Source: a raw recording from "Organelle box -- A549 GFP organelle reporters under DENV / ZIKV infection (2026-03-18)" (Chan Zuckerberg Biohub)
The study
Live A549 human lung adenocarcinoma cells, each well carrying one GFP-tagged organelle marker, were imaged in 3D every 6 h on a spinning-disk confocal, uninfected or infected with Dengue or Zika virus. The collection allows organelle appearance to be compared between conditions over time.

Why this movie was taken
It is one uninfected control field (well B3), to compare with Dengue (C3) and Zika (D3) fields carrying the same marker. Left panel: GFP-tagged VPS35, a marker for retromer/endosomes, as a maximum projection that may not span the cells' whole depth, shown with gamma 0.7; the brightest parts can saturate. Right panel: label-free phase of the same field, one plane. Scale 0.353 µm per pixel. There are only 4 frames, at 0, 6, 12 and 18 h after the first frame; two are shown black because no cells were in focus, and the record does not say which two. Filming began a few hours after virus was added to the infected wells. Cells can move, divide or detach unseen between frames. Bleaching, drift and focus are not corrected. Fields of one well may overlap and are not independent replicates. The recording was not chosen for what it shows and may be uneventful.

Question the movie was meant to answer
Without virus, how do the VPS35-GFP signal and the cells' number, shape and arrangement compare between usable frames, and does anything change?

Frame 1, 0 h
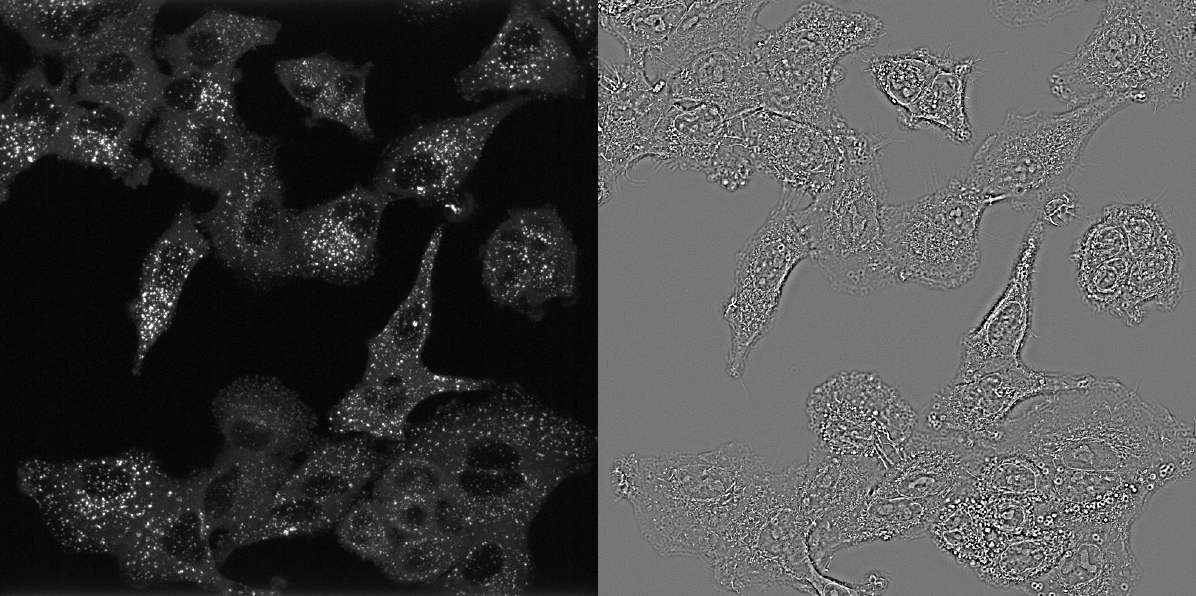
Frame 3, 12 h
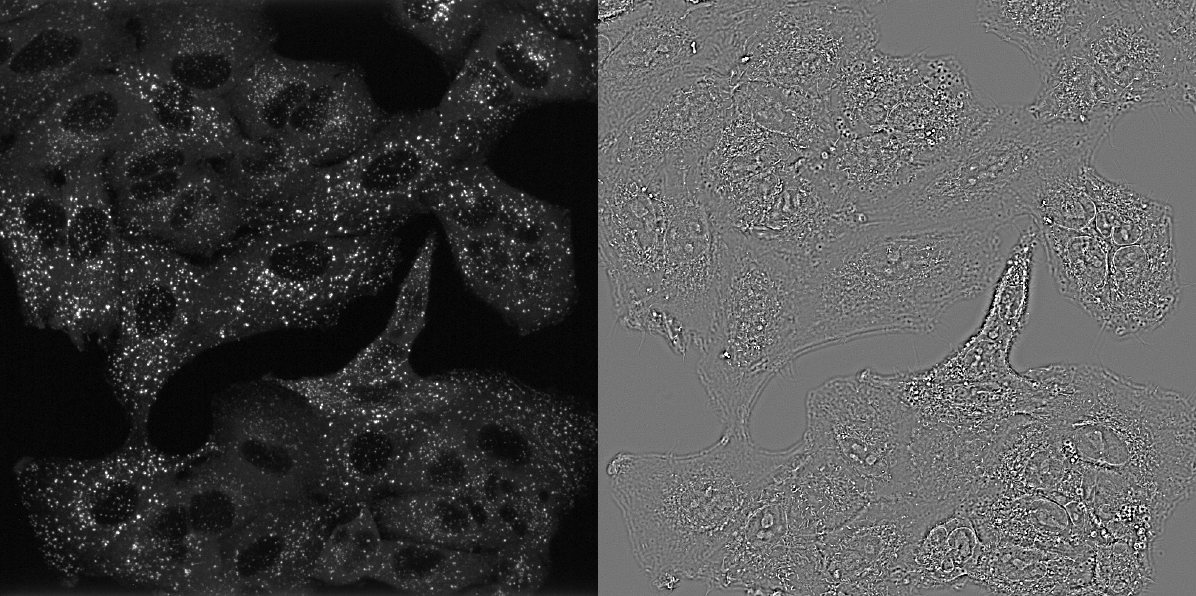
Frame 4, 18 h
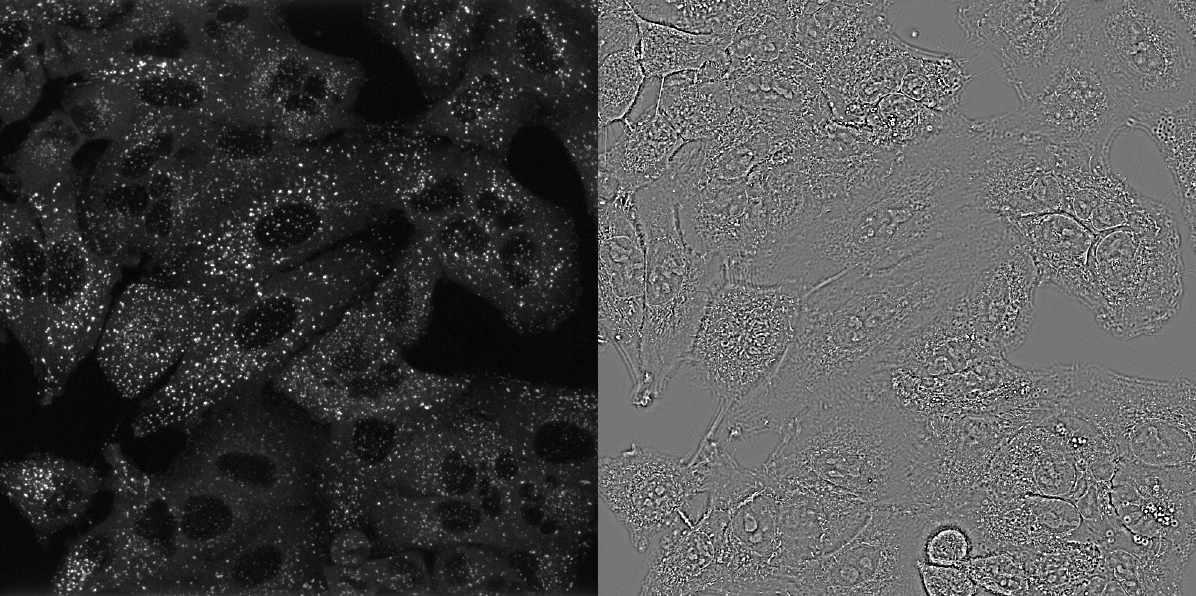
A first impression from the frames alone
Retromer puncta persist and fill a probable mitotic cell, including its former nuclear area. Seen: VPS35 haze and many puncta extend across the centre of this cell, where interphase neighbours show a dark nucleus. Puncta look finer and denser toward the middle and coarser toward the margin. Phase shows rod- and loop-like central bodies. Established: the nuclear envelope opens in prometaphase, letting cytosolic protein mix in, and many membrane-trafficking steps are altered in mitosis. Inference: VPS35 stays on endosomes during early mitosis rather than dispersing to the cytosol. The fine central puncta could be endosomes gathered around the spindle poles or a projection of a thicker cell. One static frame cannot separate these or prove mitosis.

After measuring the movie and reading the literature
Endosome dots persist in a probably dividing cell
In one uninfected lung-cancer cell that is probably starting to divide, the sorting-endosome protein VPS35 stays in bright dots, and its faint diffuse glow fills the cell with no nucleus-sized dark hole.

What cannot be settled comes first: the movie has no DNA or envelope marker, z-stack or close time sampling. Mitosis, its stage and retention of VPS35 through division are therefore untested, and the finding rests on one prometaphase-like cell, with no second example in five further movies.

That cell is real. At 18 h a compact, granular cell lacks the dark nuclear hole seen in its neighbours' diffuse VPS35-GFP haze. Its largest haze-poor area is 13 µm2; 12 of 12 interphase nuclei in the same frame give 163-298 µm2. Haze at its centre equals that around it, ratio about 1.03, whereas detected interphase nuclei have a median near 0.4. These controls were found by being dark, and hole-free patches of cytoplasm are common (150), so the test works only inside a cell outline, which was drawn by hand.

Phase shows rods and loops in a roughly radial central rosette, without nuclear rim or nucleoli. By shape they look like condensed chromosomes. By texture strength they do not stand out from interphase nuclei. Open mitosis, probably prometaphase, is the best reading at about 85%; a nucleus hidden in the projection is the main rival.

Bright puncta persist: 135 spots, with 0.45-0.47 of the signal, at about the 90th percentile of 256 interphase areas. This cell shows no wholesale loss of puncta.

Evidence against a general rule is that three other likely dividing cells or pairs keep puncta but at fractions of 0.243, 0.280 and 0.213, all below the interphase median of 0.312 and inside its range. Partial release or the thicker haze of rounded cells could explain this; the data cannot choose.

The projection could produce part of the original claim. Interphase nuclei also carry overlying puncta at about 0.7-0.9 of the surrounding density, so puncta over the centre do not show endosomes inside the chromosome region. Projection could also hide a nucleus under thick cytoplasm. Gamma was undone, 0.26% of the cell's pixels saturate, and frames are not averaged here. The finer, denser centre is not confirmed: density is nearly flat with radius and central spots are slightly larger; a lower threshold gave only a mild excess.

The nearest paper opened, PMC6163544, shows RAB5 endosomes persisting and entering the spindle region in prometaphase; a review says endosomes disperse in mitosis (PMC4756281). The record has no paper. What remains new is only VPS35 as the marker, in one probable case.

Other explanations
1) Intact nucleus hidden in the projection by cytoplasm above or below (about 10%). For: some cells have shallow holes. Against: haze (median 0.060) is within frame-4 rings (0.039-0.072), no bright phase halo, no rim or nucleoli.
2) Late prophase with the envelope only starting to open: counted as mitosis; not separable.
3) Dying, vacuolated or unusually granular cell (about 5%). Against: flat cell, no blebs, rods confined to a central rosette.
4) Partial release of VPS35 in mitosis: not excluded. All three other likely dividing cells or pairs fall below the interphase median, within its range. Rounding and thickness also raise haze and would lower the fraction without release; masks differ.
5) Endosomes gathered at spindle poles: radial density gives no support; a weak left-side excess and the lower-threshold excess leave it open in 3D.
6) Puncta inside the chromosome region: cannot be told from puncta above or below it.

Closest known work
Nearest: PMC6163544 (passages opened). YFP-RAB5 endosomes in U2OS cells cluster at spindle poles in late G2/prophase, enter the spindle region in prometaphase and move on spindle microtubules in metaphase. Same: endosomes persist in mitosis and enter the former nuclear space. Different: RAB5/APPL1, another cell line, staged live cells. Left as new: only the marker, VPS35, in A549, in one probable cell.
PMC4756281 (review, passages opened): early and recycling endosomes and lysosomes disperse at mitotic entry; some concentrate near poles. No passage on retromer, VPS35 or sorting nexins was returned.
PMC6957743 (passages opened): leaky lysosomes lie near chromatin in prometaphase; other organelle.
PMC12941254 (passages opened): VPS35 knockout slows HEK293 proliferation; passages returned do not give VPS35 location in mitosis.
PMC5843628 (abstract only): phosphorylation releases SNX3 from endosomes; the abstract does not mention mitosis.

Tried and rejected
Phase texture as chromosome detector: failed. Radial puncta gradient: not found. Hole-free disc alone as a sign of mitosis: rejected, 150 such patches of radius 24 px or more exist; replaced by the largest hole within a cell outline. First spot counter gave zero in one mask (radius 24), a masking fault; redone in a check. Unthresholded punctate fraction gave 0.32 in empty background; replaced. Whole-cell candidate against perinuclear rings was unmatched; repeated with similar areas. Automatic cell outline merged with neighbours, so a hand outline was used. The 12 control nuclei in a check were chosen from detected dark nuclei. Precursor at 12 h: a cell with a dark nucleus lies nearby, identity not established.

